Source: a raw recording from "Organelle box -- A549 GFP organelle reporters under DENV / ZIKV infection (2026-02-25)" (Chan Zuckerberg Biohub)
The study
Live human lung adenocarcinoma A549 cells, each well carrying one GFP-tagged organelle marker, were imaged in 3D every 6 h on a spinning-disk confocal in two uninfected wells, one Dengue-virus well and one Zika-virus well. The collection allows organelles and cell shape to be compared with and without infection.

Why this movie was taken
It is one of 17 uninfected control fields for this marker (wells A4 and B4; this is B4), a baseline for the infected wells. It was not chosen for what it shows and may be uneventful. Left: GFP-tagged ATP1B3, a plasma-membrane marker, as a maximum projection that may not span the whole cell depth (gamma 0.7, fixed contrast; brightest parts can saturate). Right: label-free phase reconstructed from brightfield, one plane. No channel reports infection. Scale 0.352 µm per pixel. Only 4 frames, at 0, 6, 12 and 18 h after the first; cells can move, divide or detach unseen in between. Bleaching, drift and focus are uncorrected. Fields of one well may overlap and are not independent replicates.

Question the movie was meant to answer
Without virus, how do the ATP1B3 signal and the shape, number and arrangement of the cells compare across the 18 h, and does anything change?

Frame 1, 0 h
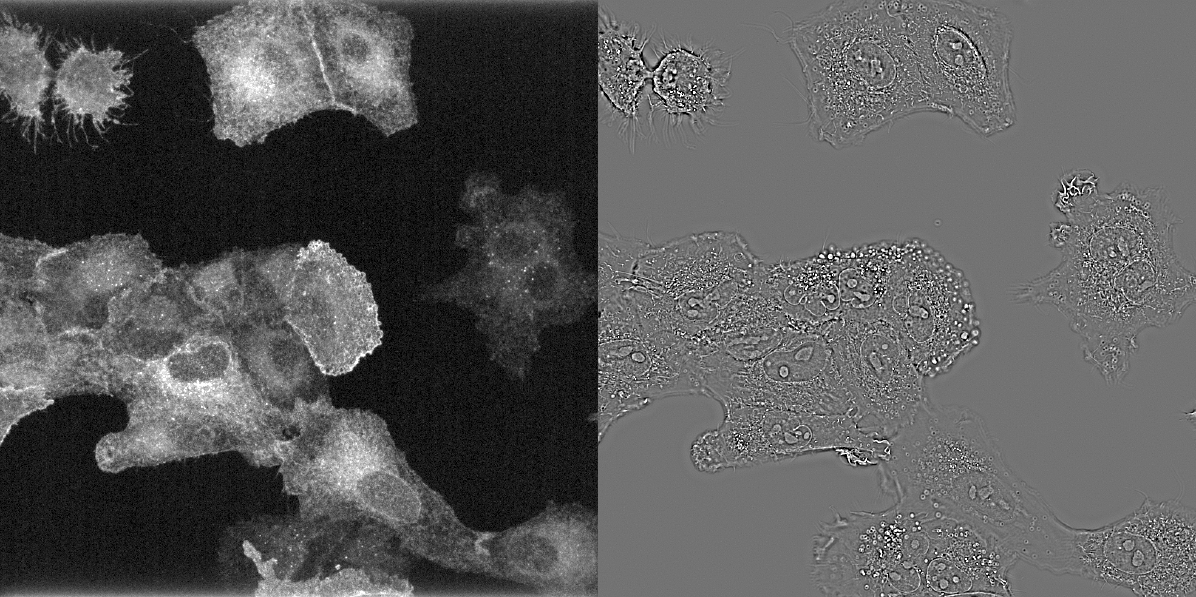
These A549 cells, an epithelial lung cancer line, carry GFP on ATP1B3, a β subunit of the Na⁺/K⁺-ATPase. In other work, only assembled α:β pumps leave the ER for the plasma membrane, while unpaired subunits are held back and degraded [PMC8192048]; at the surface the pump exports Na⁺ and imports K⁺, setting ion gradients and cell volume. The marker should therefore outline the cell surface and also reveal pump subunits in transit. With no virus here, the series asks how much the marker, cell shape and cell number vary on their own over 18 h.

The cells are subconfluent, covering about half the field in a cohesive island with smaller groups around it. ATP1B3 lines free edges and the contact between two paired cells, but also fills the perinuclear cytoplasm, rims some nuclei and marks puncta, probably ER/nuclear envelope and endosomes or lysosomes. Signal differs widely between neighbours, perhaps through unequal expression. One bright cell at the island's margin has a beaded edge of small ATP1B3-lined rings, probably blebs or ruffles. Refractile bodies crowd the same margin in phase, but they do not line up with the rings and also fill dimmer neighbours, so they may be lipid droplets or other dense granules. Two rounded cells joined by a narrow neck, bristling with thin fibres, are probably daughters finishing cytokinesis, so the population appears to be proliferating.

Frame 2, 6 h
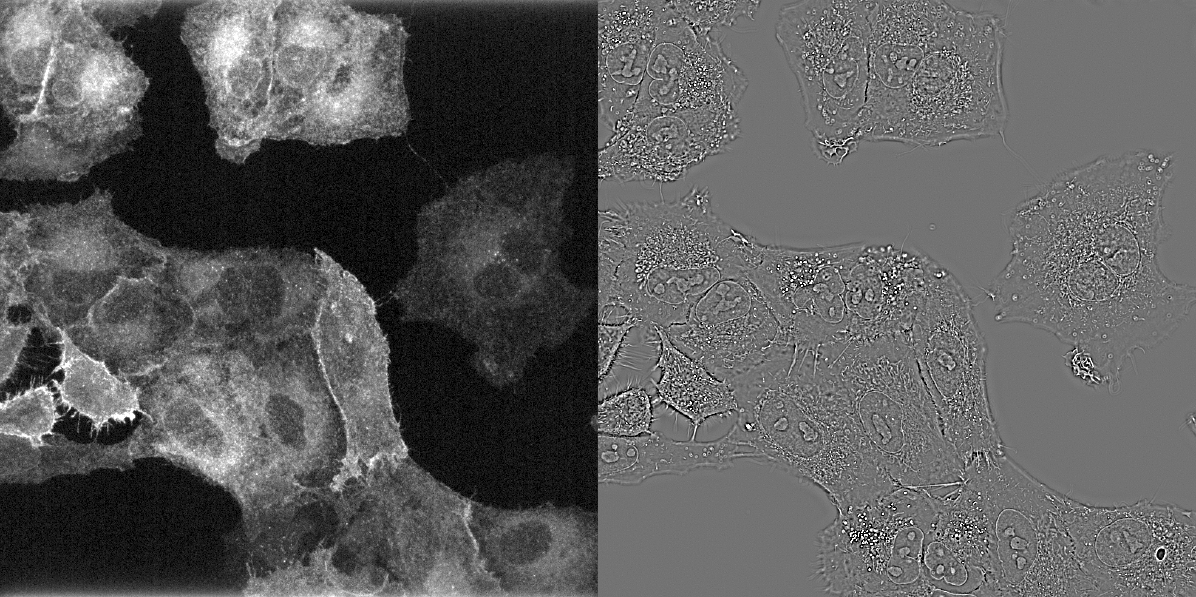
The uninfected cells are spreading, rearranging and probably still dividing, and now cover about 63% of the field. Where the two rounded cells sat, flat neighbours share a bright ATP1B3-lined contact, as expected if the daughters finished cytokinesis and respread, though their identity is inferred. The paired cells beyond them now hold three nuclei instead of two, two of them abutting, so one has probably divided its nucleus or a cell has arrived from outside the field.

A gap has opened inside the island where cells were continuous at 0 h. Two compact cells, and part of a third at the field's edge, stand in it on thin ATP1B3-positive fibres. They may be newly divided daughters or cells that contracted away from their neighbours; in other work, interphase cells losing adhesion also round up on retraction fibres [PMC10165398]. Their bright signal could simply reflect more membrane stacked in a thicker cell.

The bright marginal cell, if the same one, has lengthened along the island's edge and lost most of its beaded rim and refractile bodies, so its bleb-like edge was temporary. ATP1B3 now sharply lines its inner border. The isolated dim cell has spread from about 2,300 to 3,300 µm²; no ATP1B3-lined border separates its two nuclei, so it is probably one binucleate cell. Large differences in shape and signal are thus part of the uninfected baseline.

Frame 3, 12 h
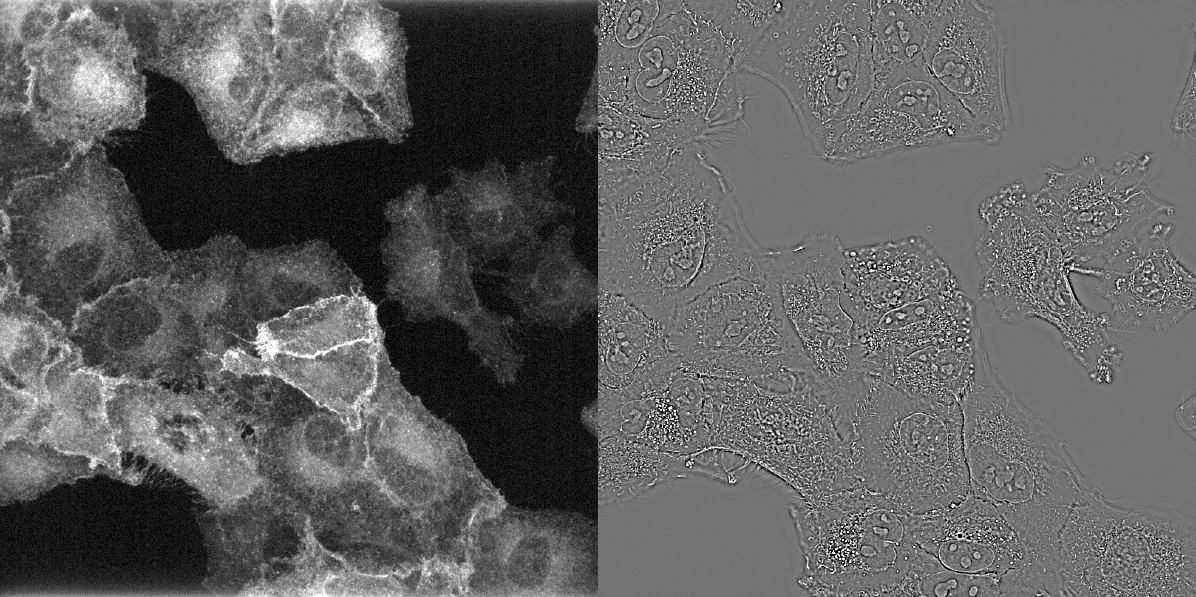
The uninfected cells keep dividing, spreading and closing ranks, covering about 70% of the field. Where one bright marginal cell stood at 6 h, two similarly bright cells share a sharp ATP1B3-lined contact, each with its own nucleus in phase. Together they carry only about 15% more ATP1B3 signal than that one cell did, as expected if a division shared out its marker and not if a second bright cell had moved in. Their edges end in dense ATP1B3-rich ruffles or fibres, and refractile bodies again line their outer margin.

The compact cells in the gap have probably flattened against their neighbours, leaving a small fibre-spanned slit at the margin. ATP1B3 there is nearly as bright as before, so a passing stack of membrane is not enough to explain it.

The dim binucleate cell has become three bodies, each with at least one nucleus. Their combined area and ATP1B3 signal nearly equal those of the 6 h cell, which favours its division over an arrival. All three hold at most half the field's average, as the new pair remains bright, so ATP1B3 level may be partly inherited.

The paired cells have become four, most with ATP1B3-lined contacts between them, through division or entry from outside the field. The upper-left group now bridges to both them and the island.

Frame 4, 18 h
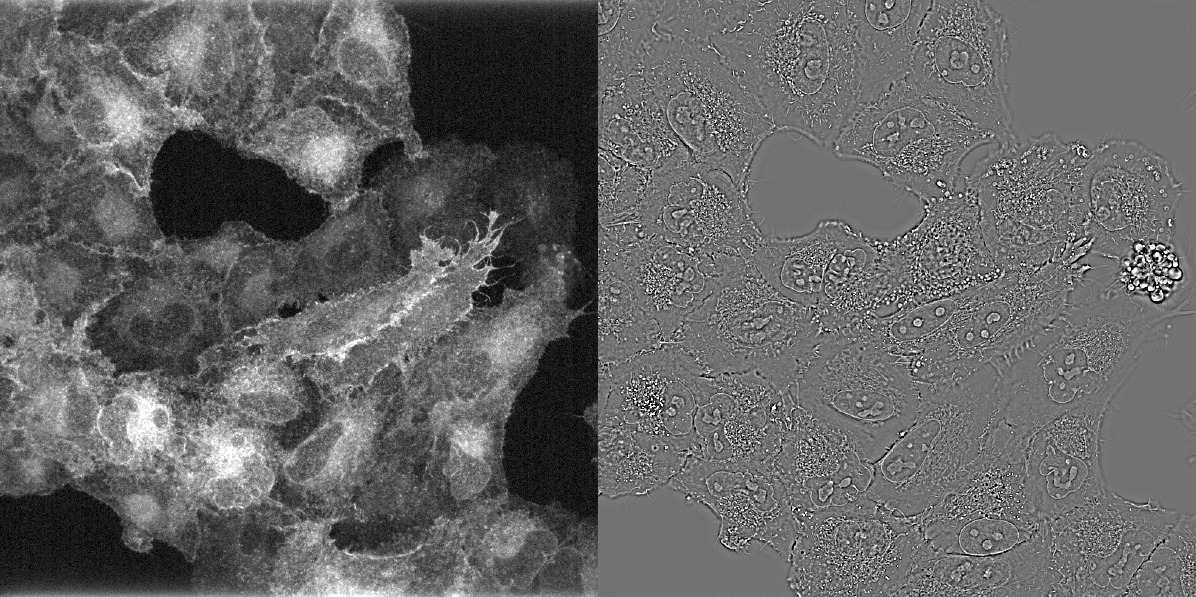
The uninfected cells have merged into a nearly continuous sheet covering about 82% of the field. The upper group, the main island and the dim cells now touch, enclosing one large cell-free hole and a few slits. Nuclei rise from roughly 27 to just over 30 in phase, consistent with proliferation, though cells may also have migrated in. At the island's lower tail, where one large nucleus lay at 12 h, two nuclei flank a sharp border, perhaps new sisters.

The bright pair, presumably the same cells, has stretched into parallel spindles, together roughly 100 µm long, reaching across the space that separated the island from the dim cells. ATP1B3 still marks their shared contact, now broader and jagged, perhaps where membranes fold or overlap. Branched ATP1B3-lined fibres fringe the outer end; they could be exploratory protrusions or retraction fibres.

Two dim cells have flattened, the larger perhaps with two nuclei. Near the third's position lies a cluster of round, refractile bodies with only a few weakly ATP1B3-positive blebs. That cell probably died by apoptosis, although a drifting corpse would look similar.

ATP1B3 stays uneven, and cells bright around the nucleus were present from the start. Average signal over cell area stays within about 7% across 18 h, so the baseline includes spreading, crowding, shape change and probably a death without virus, but no field-wide marker shift.

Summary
A549 cells carry GFP on ATP1B3, a β subunit that in other work leaves the ER only when paired with the catalytic α subunit of the Na⁺/K⁺-ATPase [PMC8192048]. The marker therefore reports surface outline plus internal pools, here probably ER/nuclear envelope and endosomes or lysosomes. At 0 h the uninfected cells formed an island and smaller groups, with two rounded cells probably finishing cytokinesis. By 6 h flat cells sharing an ATP1B3-lined contact occupied that spot, a gap had opened in the island around compact, bright cells, and a pair of cells at the field's upper border held three nuclei. By 12 h the gap had mostly closed and the upper pair had become four cells. Two bright cells, probably daughters, stood where one bright marginal cell had been, and the dim, two-nucleus cell had become three bodies. By 18 h the groups had merged around a cell-free hole, the bright pair had elongated, and a refractile cluster near the third dim cell's last position suggested a death. Division, spreading and migration together probably filled the space, although no division was followed from start to finish.

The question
The movie answers partly. Cell number and arrangement clearly change: by hand count, visible nuclei rise from about 20 at 0 h to just over 30 at 18 h, with lobed nuclei leaving a few uncertain, and cell cover rises from about 50% to 82% (compare 0 with 18 h). Division and immigration cannot be fully separated. Shapes also change, most strikingly in the bright cells (6, 12 and 18 h). ATP1B3 remains uneven, at edges, contacts and around nuclei in every frame. Its average over cell area stays within about 7%, and cells with bright centres are no more extensive at 18 h than before, so no field-wide shift appears. Three other uninfected fields also fill in, from 43–58% to 72–86% cover, with average signal falling 3–13%; one from the same well is only about 0.6 times as bright as this field. Field-to-field differences thus exceed the change over time. These few fields without tracking cannot set the range of normal variation or say anything about virus.

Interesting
1. Neighbours differ in where ATP1B3 sits as well as how much they carry. The bright marginal cells are strongly edge-weighted, while many others are bright around the nucleus. This could reflect differing ER exit, perhaps limited by available partners: in another human cell line, excess β1 was largely held in the ER [PMC11242325]. The difference is fairly clear, its cause unknown. Surface labelling of unpermeabilised cells alongside total GFP and α-subunit staining would test it.

2. Brightness may pass through division: the 12 h pair are both bright and the three dim bodies all dim. In each case the summed signal is only about 15% above that of the earlier cell, as sharing-out predicts. Confidence is moderate, because parentage is inferred. Imaging every 10 minutes with a nuclear marker, then comparing sisters with unrelated neighbours, would test it.

3. The dim cell is large, with two nuclei and no visible border between them at 0 and 6 h, three bodies at 12 h and a probable corpse nearby at 18 h. Conserved total area and signal from 6 to 12 h favour a binucleate cell dividing abnormally, then losing a daughter, but this remains speculative; two ordinary cells, one of which divided, would also fit. Frequent imaging with DNA, membrane and caspase reporters would distinguish these.

